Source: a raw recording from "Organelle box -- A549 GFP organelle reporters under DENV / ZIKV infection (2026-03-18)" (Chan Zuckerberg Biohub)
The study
Live A549 human lung adenocarcinoma cells, each well carrying one GFP-tagged organelle marker (six markers in all), were imaged in 3D every 6 hours on a spinning-disk confocal, in two uninfected wells, a Dengue-virus well and a Zika-virus well. The collection lets organelles and cell shape be compared between these conditions over time.

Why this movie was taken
It is one of 9 Zika fields with this marker, all from well D2; fields of one well may overlap and are not independent replicates. Left panel: GFP-tagged TOMM70, marking the mitochondrial outer membrane, as a maximum projection that may not span the whole cell depth (gamma 0.7, fixed contrast; brightest parts can saturate). Right panel: the same field in label-free phase, one plane, reconstructed from brightfield. Scale 0.353 µm per pixel. Only 4 frames, at 0, 6, 12 and 18 h after the first; filming began a few hours after virus was added, dose not given. No channel reports which cells are infected. Cells can move, divide or detach unseen between frames. Bleaching, drift and focus are uncorrected. The field was not chosen for what it shows and may be uneventful.

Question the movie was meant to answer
Do the mitochondrial signal, cell shape or cell number change over 18 h in a Zika-exposed well, and if so, how does this compare with uninfected and Dengue-exposed wells?

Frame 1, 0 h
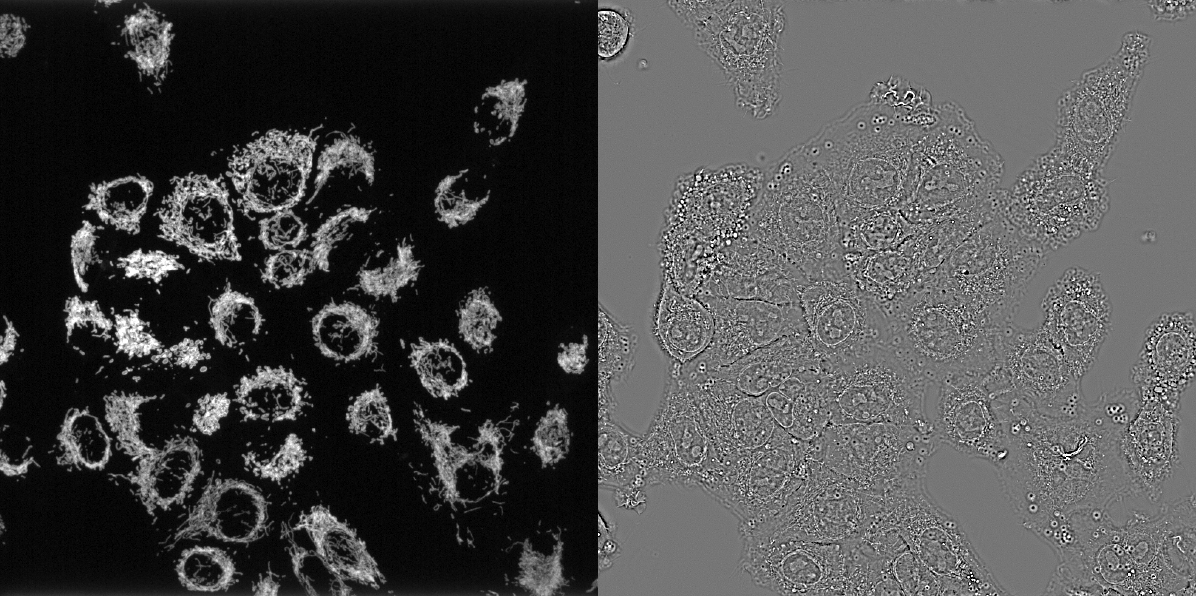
A549 cells are lung epithelial tumour cells that grow as adherent islands, and here they report on their mitochondria through TOMM70. This outer-membrane receptor takes precursor proteins from cytosolic chaperones for import, and other work also links it to antiviral MAVS signalling. Fusion and fission continually reshape the mitochondria, while microtubule motors position them. Zika virus replicates on ER membranes near the nucleus, close to these organelles. In other studies, flaviviruses fragment or elongate mitochondria depending on virus and cell type, so the experiment asks whether network form, cell shape or cell number shifts over 18 h.

A few hours after virus addition, most cells are spread and attached, forming a cohesive island with open substrate around it; one cell at the field's edge is rounded, either dividing or detaching. Mitochondria gather around the nuclei as rings or one-sided crescents, leaving the cell margins sparsely occupied. The cells already differ: some hold long, thin tubules, while several on one side of the island hold dense clumps of short rods and small rings, which suggests more fission or swelling. Some cells are also rich in vesicles or droplets. With no infection marker, and uninfected A549 cells naturally variable, none of this can yet be attributed to Zika; it is the baseline.

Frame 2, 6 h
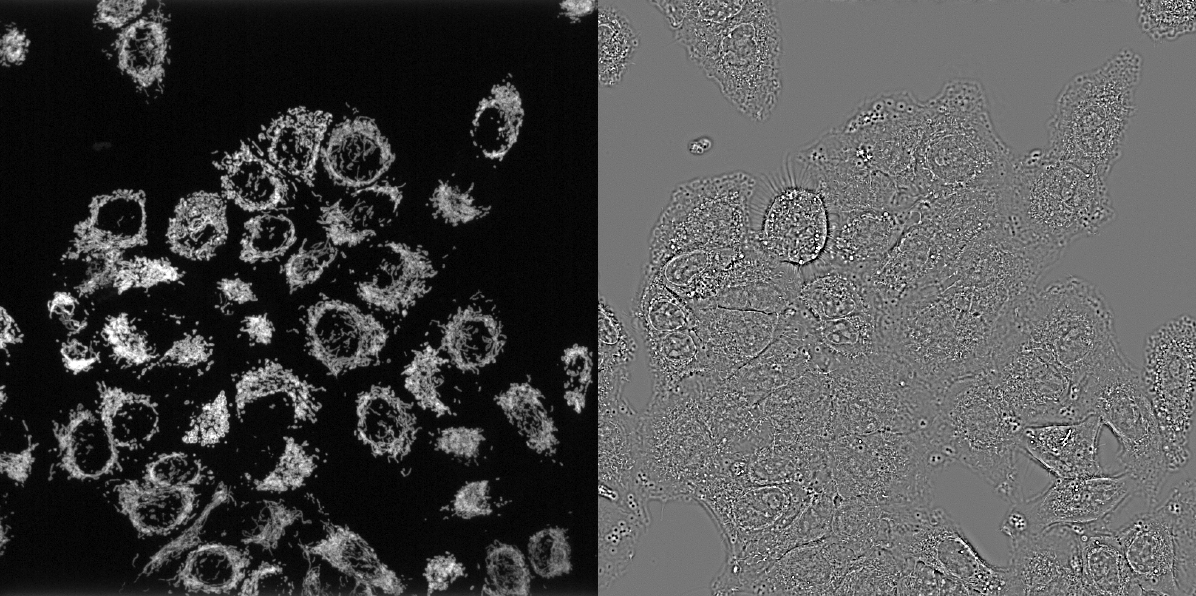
The population is still attached and still dividing, with no sign of widespread cell death. At the island's upper margin one cell has rounded up while staying tethered by thin retraction fibres, and its mitochondria now fill the compact cell body instead of ringing a clear nucleus, leaving only a small empty patch near the middle where a spindle or chromosomes could exclude them. This fits mitosis, though early detachment is possible. Toward the lower right, one broadly spread cell with long, far-reaching tubules has been replaced by two small, angular cells with compact mitochondria, which are probably its daughters; a similar small pair at the island's left edge stands where one cell was. Those divisions fell between frames. The rounded cell at the field's edge appears to have respread, which favours division over detachment at 0 h.

Mitochondria remain mostly perinuclear, and the mixture of forms is the one seen at 0 h: interior cells on the same side of the island again hold dense rods and small rings, while others keep long tubules. Across the field the mitochondrial segments are no shorter than before, so fission has not visibly gained ground. A Zika effect cannot be inferred.

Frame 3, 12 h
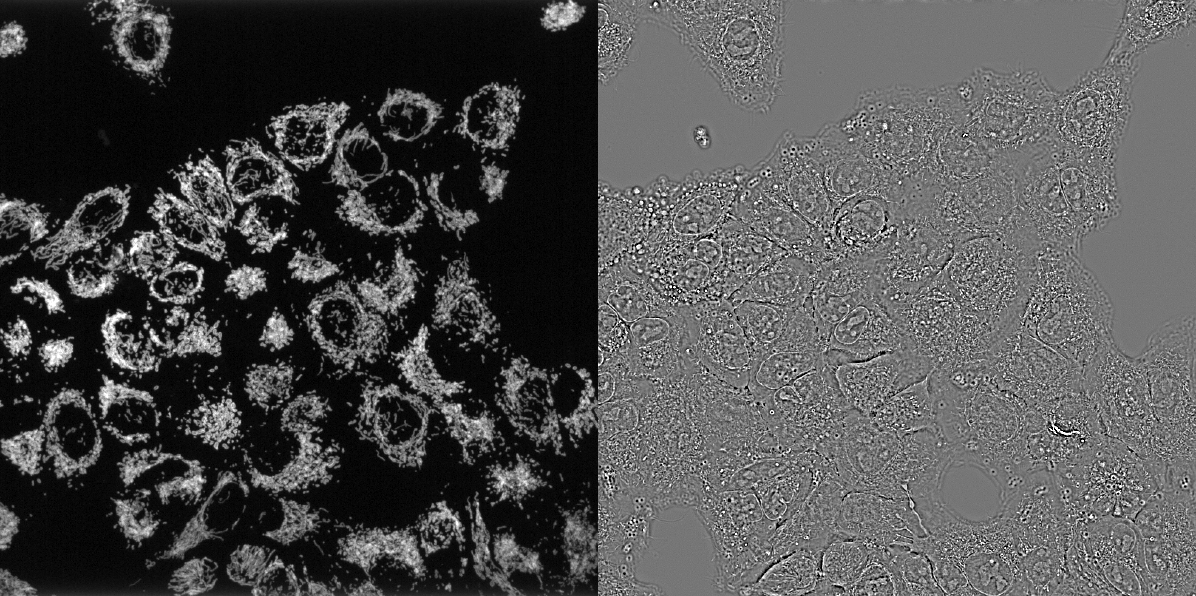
The island is closing its free space by spreading, migration and probably division, and cells now cover about four fifths of the field against roughly two thirds at 0 h. Its upper-left margin meets cells from the field's edge, a vesicle-rich cell that already touched the sheet on the right has flattened into it, and a lower gap has shrunk to a smooth round hole about 20 µm across, as expected if the bordering cells crawl inward or contract around it. Cells that crawled in from outside the field may explain part of the gain in number.

The rounded, tethered cell is gone. Near its place two cells lie side by side with long mitochondrial tubules, so they are probably its daughters, with networks re-fused after mitosis. This favours division over detachment. At the upper-right margin, a cell that had one mitochondrial mass at 6 h has been replaced by two nuclei pressed together along a fresh boundary, with a separate mitochondrial mass on each outer side: probably another division within this interval.

Mitochondrial form still differs between cells: elongated cells near the upper margin hold tubules, while many interior cells keep short rods and rings, and one compact interior clump of rings has loosened into a scattered cluster. Vesicles crowd the upper-left cells, as they did at 0 h, perhaps lipid droplets, endosomes or virus-induced vacuoles. Widespread death is not visible, and no change here is specific to Zika.

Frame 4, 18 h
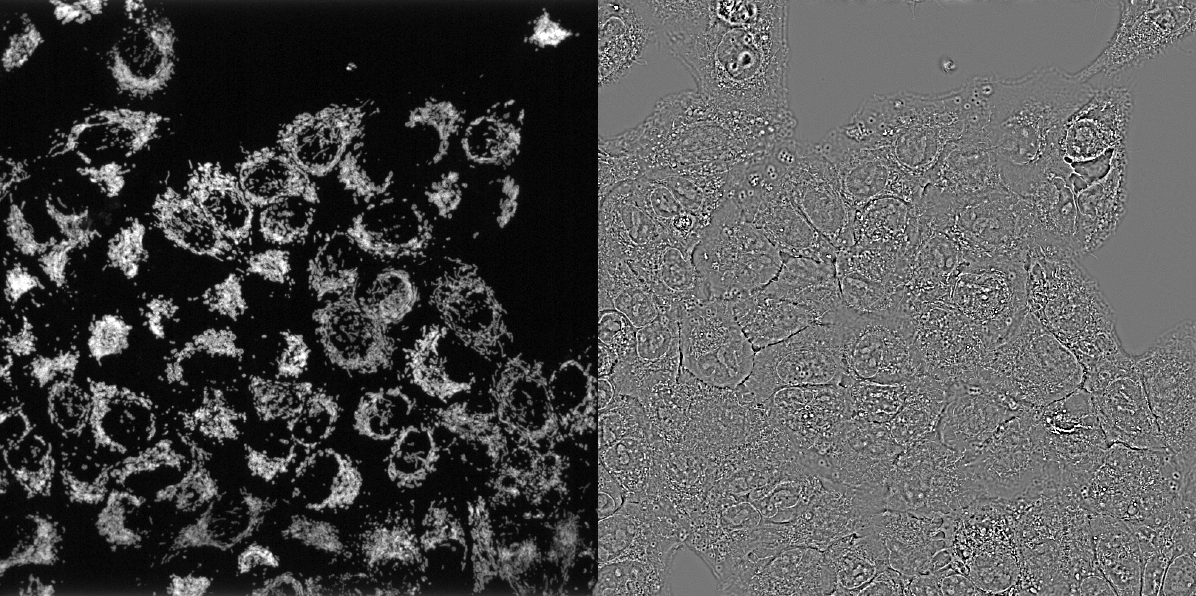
The lower part of the island is now a closed sheet, although open substrate remains above and to the right, about 15% of the field. Cells have covered the round hole, only a sliver of the lower-left gap remains, and cells at the upper left now bridge to the neighbouring group. Where one cell with a large nucleus and a wide mitochondrial ring bordered the hole at 12 h, two cells with smaller rings now lie against each other across a new border, so division probably helped fill it, together with crawling and spreading. At the upper-right margin, a sharp-edged gap roughly 15 µm wide has opened between neighbouring cells: their contacts have pulled apart locally, by contraction or rounding of one of them, while both stay attached.

Many interior mitochondria sit in one-sided clumps and crescents, and short rods and small rings dominate there, as they did on this side of the island from the start. In one crescent the mitochondria are distinct, evenly sized rings; because TOMM70 outlines the outer membrane, these may be rounded or swollen organelles. A neighbouring cell already held such rings at 6 h, so they are not a late change. Some cells keep long tubules, including one near the lower margin. Across the field the segments are at most slightly shorter than at 0 h; stress, fission, crowding or infection could each cause that.

The vesicle-crowded area at the upper left looks less crowded, which weakens the idea of steadily spreading vacuolation there, although another vesicle-rich cell now sits near the lower margin. One cell at the upper edge shows refractile inclusions up to about 5 µm lying over or within the nuclear outline, beside a refractile neighbour that may be degenerating. Widespread death is absent, and attributing any change to Zika needs the uninfected and Dengue wells.

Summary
TOMM70 sits in the outer mitochondrial membrane as an import receptor, so its signal outlines organelles shaped by fusion and fission and positioned by microtubule motors. At 0 h, spread A549 cells form an island with open substrate around it, and most mitochondria ring or cap the nuclei. Some cells already hold short rods and small rings while others hold long tubules, and that mixture persists. At 6 h one tethered cell has rounded up with mitochondria filling its body; by 12 h two adjacent cells with long tubules lie near its former place, so it probably divided and its daughters probably rebuilt their networks. Other probable divisions fall between frames: at the lower right by 6 h, at the upper-right margin by 12 h and beside the round hole by 18 h. Crawling, spreading and division raise the covered area from about two thirds of the field to about 85%, closing the lower hole and joining the island to neighbours at the upper left. At 18 h a local gap opens between cells at the upper-right margin, but most cells stay attached throughout. Zika is known to replicate on nearby ER membranes, but nothing here shows which cells are infected.

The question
The movie answers partly. Visible cell number rises by roughly half, from about 40 to about 60 by eye, through division plus an unknown share of immigration. Cell shape changes mainly through spreading and packing, without widespread rounding or loss. Mitochondrial form changes little: segments are at most about a tenth shorter at 18 h than at 0 h, a difference that varies with the detection threshold and coincides with crowding. TOMM70 brightness shows no clear trend, and projection depth, bleaching and focus are uncontrolled.

Companion fields suggest that most of this is ordinary growth. Three uninfected fields, one Dengue field and one other Zika field also fill in, and the uninfected ones contain rounded cells, one-sided crescents, compact clumps and small rings, some already at 0 h. Segments shorten by about 10% in both Zika fields examined and by 0 to 5% in the uninfected and Dengue fields, but the ranges overlap, this field started with the shortest segments, and the Zika fields share one well. A Zika effect is therefore neither shown nor excluded. Cytopathic timing in A549 cells depends strongly on dose (PMC9431523), which is unknown here, and in retinal pigment cells Zika's mitochondrial fragmentation was scored at 48 h (PMC7381349), so 18 h of filming may be too early.

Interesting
1. One-sided mitochondria need care in this system. In A549 cells Zika replication vesicles gather on one side of the nucleus in about 80% of cells by 24 h, and in West Nile infection mitochondria had condensed with them by 30 h (PMC13288479). The crescents and clumps here could look like that, but they are present at 0 h and in uninfected wells. Confidence is high that the layout alone is not diagnostic. Test: score asymmetry against local density in uninfected wells and in Zika wells stained for double-stranded RNA.

2. Evenly sized mitochondrial rings recur in interior cells, clearly in one cell at 6 h and in a crescent nearby at 18 h. They could be swollen organelles, curled tubules or indented spheroids, which in other cells form within minutes of membrane-potential loss and look like rings (PMC5762872). Similar forms occur in uninfected wells, so confidence in any viral cause is low. Test: image 3D stacks with a matrix marker and membrane-potential dye, then use electron microscopy.

3. A cell near the upper edge shows large inclusions over its nuclear outline at 18 h that are absent at 12 h, beside a refractile neighbour. They could be vacuoles, engulfed debris or early degeneration. Confidence is high that they are new and low on identity. Test: image every few minutes with LAMP1, lipid, cell-death and viral markers.

